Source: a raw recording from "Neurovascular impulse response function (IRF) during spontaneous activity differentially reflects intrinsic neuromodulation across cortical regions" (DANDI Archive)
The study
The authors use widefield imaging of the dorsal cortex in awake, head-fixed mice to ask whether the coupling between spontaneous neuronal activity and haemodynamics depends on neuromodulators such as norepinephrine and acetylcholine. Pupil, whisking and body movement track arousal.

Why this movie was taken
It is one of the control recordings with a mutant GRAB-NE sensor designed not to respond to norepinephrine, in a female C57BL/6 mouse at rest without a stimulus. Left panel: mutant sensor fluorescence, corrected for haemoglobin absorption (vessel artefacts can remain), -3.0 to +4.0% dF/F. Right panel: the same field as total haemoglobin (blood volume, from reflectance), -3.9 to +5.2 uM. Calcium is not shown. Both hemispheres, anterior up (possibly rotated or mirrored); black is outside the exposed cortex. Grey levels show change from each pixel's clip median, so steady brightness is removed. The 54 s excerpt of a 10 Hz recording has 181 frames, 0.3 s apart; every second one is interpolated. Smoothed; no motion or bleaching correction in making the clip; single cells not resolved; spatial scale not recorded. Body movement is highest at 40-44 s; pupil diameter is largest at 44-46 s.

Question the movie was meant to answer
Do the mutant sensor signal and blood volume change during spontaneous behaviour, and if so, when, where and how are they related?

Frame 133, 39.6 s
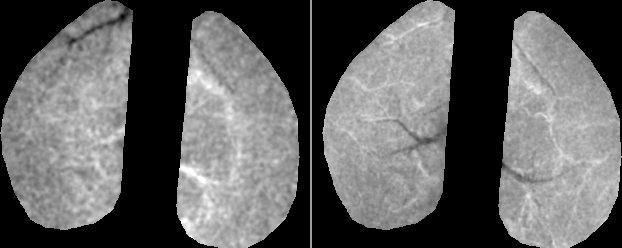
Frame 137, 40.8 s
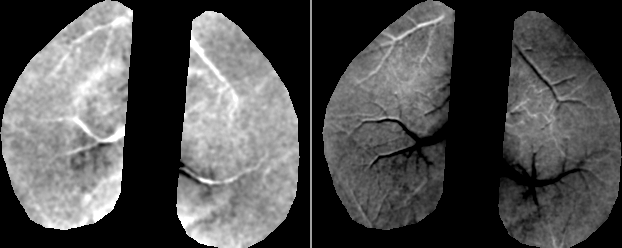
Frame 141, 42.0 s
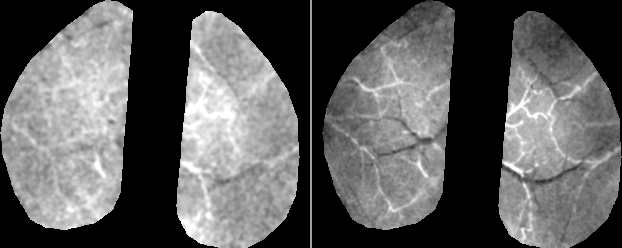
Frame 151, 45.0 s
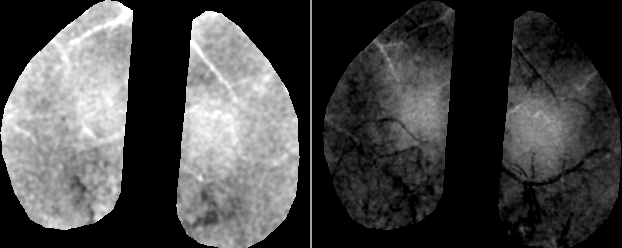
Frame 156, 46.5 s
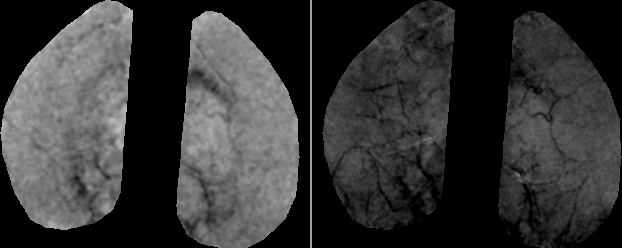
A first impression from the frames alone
A sensor designed not to bind norepinephrine brightens by about 2% during movement while blood changes sign. Frames: fluorescence rises across both hemispheres at 40.8 s and stays high to 45.0 s, then decays by about 46.2 s as movement ends. Over this period tissue blood is below its median (40.8 s), well above it (43.2 s) and far below it again (45.0 s). A fixed blood-absorption error cannot give a same-sign plateau. Medial patches rise most and posterior-medial tissue least, so a uniform illumination change is not the whole explanation. Inference: movement or focus, autofluorescence, pH, oxygenation or residual ligand sensitivity could contribute. Its time course resembles an arousal-linked norepinephrine signal. It is one bout.

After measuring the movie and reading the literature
Norepinephrine-blind sensor still brightens when mice become aroused
In all four short clips examined, from three mice, a fluorescent sensor mutated so that it should not detect norepinephrine still brightened by about 1-2% across the exposed cortex when the animal moved and its pupil widened; the cause is untested.

The mutant sensor is the control that should stay flat when norepinephrine rises. It does not. In the main clip its fluorescence averages 1.95% above the clip median from 40.8 to 45.0 s, against at most 0.38% in any other window of that length, and every pixel in the mask rises. Blood volume goes from below its median to 2.5 uM above and then 2 uM below in the same seconds. The first reader's description holds, apart from a noisier start at 39.6 s and a decay already under way by 45.6 s.

It is not one bout. In 4 of 4 mutant clips, from three mice, the signal follows pupil diameter (r 0.68-0.86) and movement (0.42-0.71), above every circular shift, and correlates best with movement about 2 s earlier. Event rises in the other clips are 1.1-1.9%. The clips are short excerpts and may have been chosen for activity, so full recordings could show weaker coupling. In one clip the chosen event is not the largest window. Two functional-sensor clips from one mouse vary more (sd 0.92-1.42% against 0.49-0.78%), but per pupil point the mutant is not smaller, so relative size is unsettled.

Two parts seem to be added together. In mouse B6_251 (2 of 4 clips) the event map follows blood volume (r 0.77 and 0.73), as over-correction for haemoglobin would give; this could account for its bright medial patches. The two other mice lack that event pattern. Beneath it is a broad rise that total haemoglobin at lags of -1.2 to 6 s cannot rebuild. Displacement is partly confounded with it (r 0.53), but similarly displaced frames at 39.0 and 54.0 s are not bright, and a model trained outside the bout leaves 1.86% of the plateau. Focus change is untested.

The rise is seen; its cause is not. I favour arousal-linked oxygenation incompletely removed by the absorption correction, since locomotion raises oxygenation broadly even without vasodilation (PMC6893036). Axial movement, flavoprotein fluorescence and weak residual binding remain possible. Deciding needs oxy- and deoxyhaemoglobin, raw channels, GFP or sensor-free mice, and adrenergic drugs, none of them available here.

Ligand-independent locomotion signals are already known: GFP brightens by about 1% and widefield GRAB-NE1m looks like GFP (PMC12119086). What is added is a purpose-built norepinephrine mutant, a haemoglobin correction already applied, and pupil tracking over dorsal cortex. The source paper was not readable and may report this control. It is a useful caution and a new case of a known kind.

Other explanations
1. Error proportional to total haemoglobin alone: insufficient in 4 of 4 clips. Thirteen HbT lags (-1.2 to 6 s) explain 13-23% of variance, residual pupil r 0.62-0.80; subtracting 0.5%/uM leaves r 0.55-0.79. HbT stays near -2 uM at 46.2-46.8 s while fluorescence falls to 0.65 and 0.13%.
2. Movement or focus, about 25%, not excluded. For: edge-displacement score correlates with the signal (r=0.53) and is largest in the bout; HbT edge energy correlates with the signal at 0.59, 0.57, 0.19, 0.69. Against: similar displacement at 54.0 s with -0.39%; displaced edges at 39.0 s with -0.32%; 44.4-45.0 s is bright with small scores (0.16-0.22); a model trained outside the bout explains 5% and leaves 1.86 of 1.95% (weak test, it extrapolates). Pupil correlation after removing edge energy is 0.67-0.79; the signal correlates best one 2-s bin after movement in 4 of 4. Axial focus untestable.
3. Flavoprotein autofluorescence or pH, about 20%. For: corrected green autofluorescence rises with stimulation in awake mice (PMC5759369). Against: share under a sensor unknown; PMC12119086 argues pH is negligible.
4. Residual ligand sensitivity, about 15-20%. For: pupil tracking resembles the functional sensor; slope per pupil point in the mutant (0.080-0.209%) is not smaller than in the functional clips (0.071-0.081%), though pupil scales differ between mice. Against: designed mutant; no drug test.
5. Bleaching, clipping, illumination drift: unlikely given return to baseline, at most 4.3% clipping and the uneven pattern.
6. jRGECO1a crosstalk: unlikely; C57BL/6 mice, genotype field GRAB_NE_mutant.

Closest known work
Nearest: PMC12119086 (opened). GFP, which has no ligand, rises about 1% at locomotion onset under two-photon; widefield GFP responds to locomotion; widefield GRAB-NE1m responses resemble GFP; attributed to haemodynamic occlusion. Same: ligand-independent green signal of similar size with behaviour. Differs: GFP rather than a norepinephrine mutant; V1 and ACC onset averages rather than dorsal-cortex maps with blood volume and pupil. Left as new: the mutant GRAB-NE case, persistence after a haemoglobin correction, and pupil tracking, in 4 clips from 3 mice.
PMC6893036 (opened): locomotion raises cortical oxygenation even with vasodilation blocked; supports one mechanism, no sensor.
PMC11177117 (opened): related four-channel widefield system and model-based correction with GRAB-ACh; no mutant in passages read.
PMC5759369 (opened): haemoglobin-corrected flavoprotein signal in awake mice; sensory stimulation, not arousal.
PMC10089924 (opened): GRAB-NE haemodynamic contamination and pupil, two-photon; no mutant in passages read.
PMC11134306 (opened): GRAB-NE2h in prefrontal cortex; no mutant control in passages read.
PMC13251989 (opened): acetylcholine and arousal; search words for a mutant control gave no match.

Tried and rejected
Vessel pixels as the source: low-edge tissue agrees at r>=0.98. HbT at 13 lags: R2 0.13-0.23. Lateral displacement templates from 54.0 and 39.0 s: do not predict the plateau, though the first correlates with the signal (0.53) and extrapolation limits the test. Movement beyond pupil: in a joint fit, pupil weights 0.54, 0.73, 0.58, 0.81 and movement 0.46, 0.30, 0.14, 0.05, so movement itself adds little in two clips. Registration was impossible (no static image); oxygenation was not shown. A first script crashed on formatting and was rerun. PMC12611781 and PMC10661869 are not in the open collection.

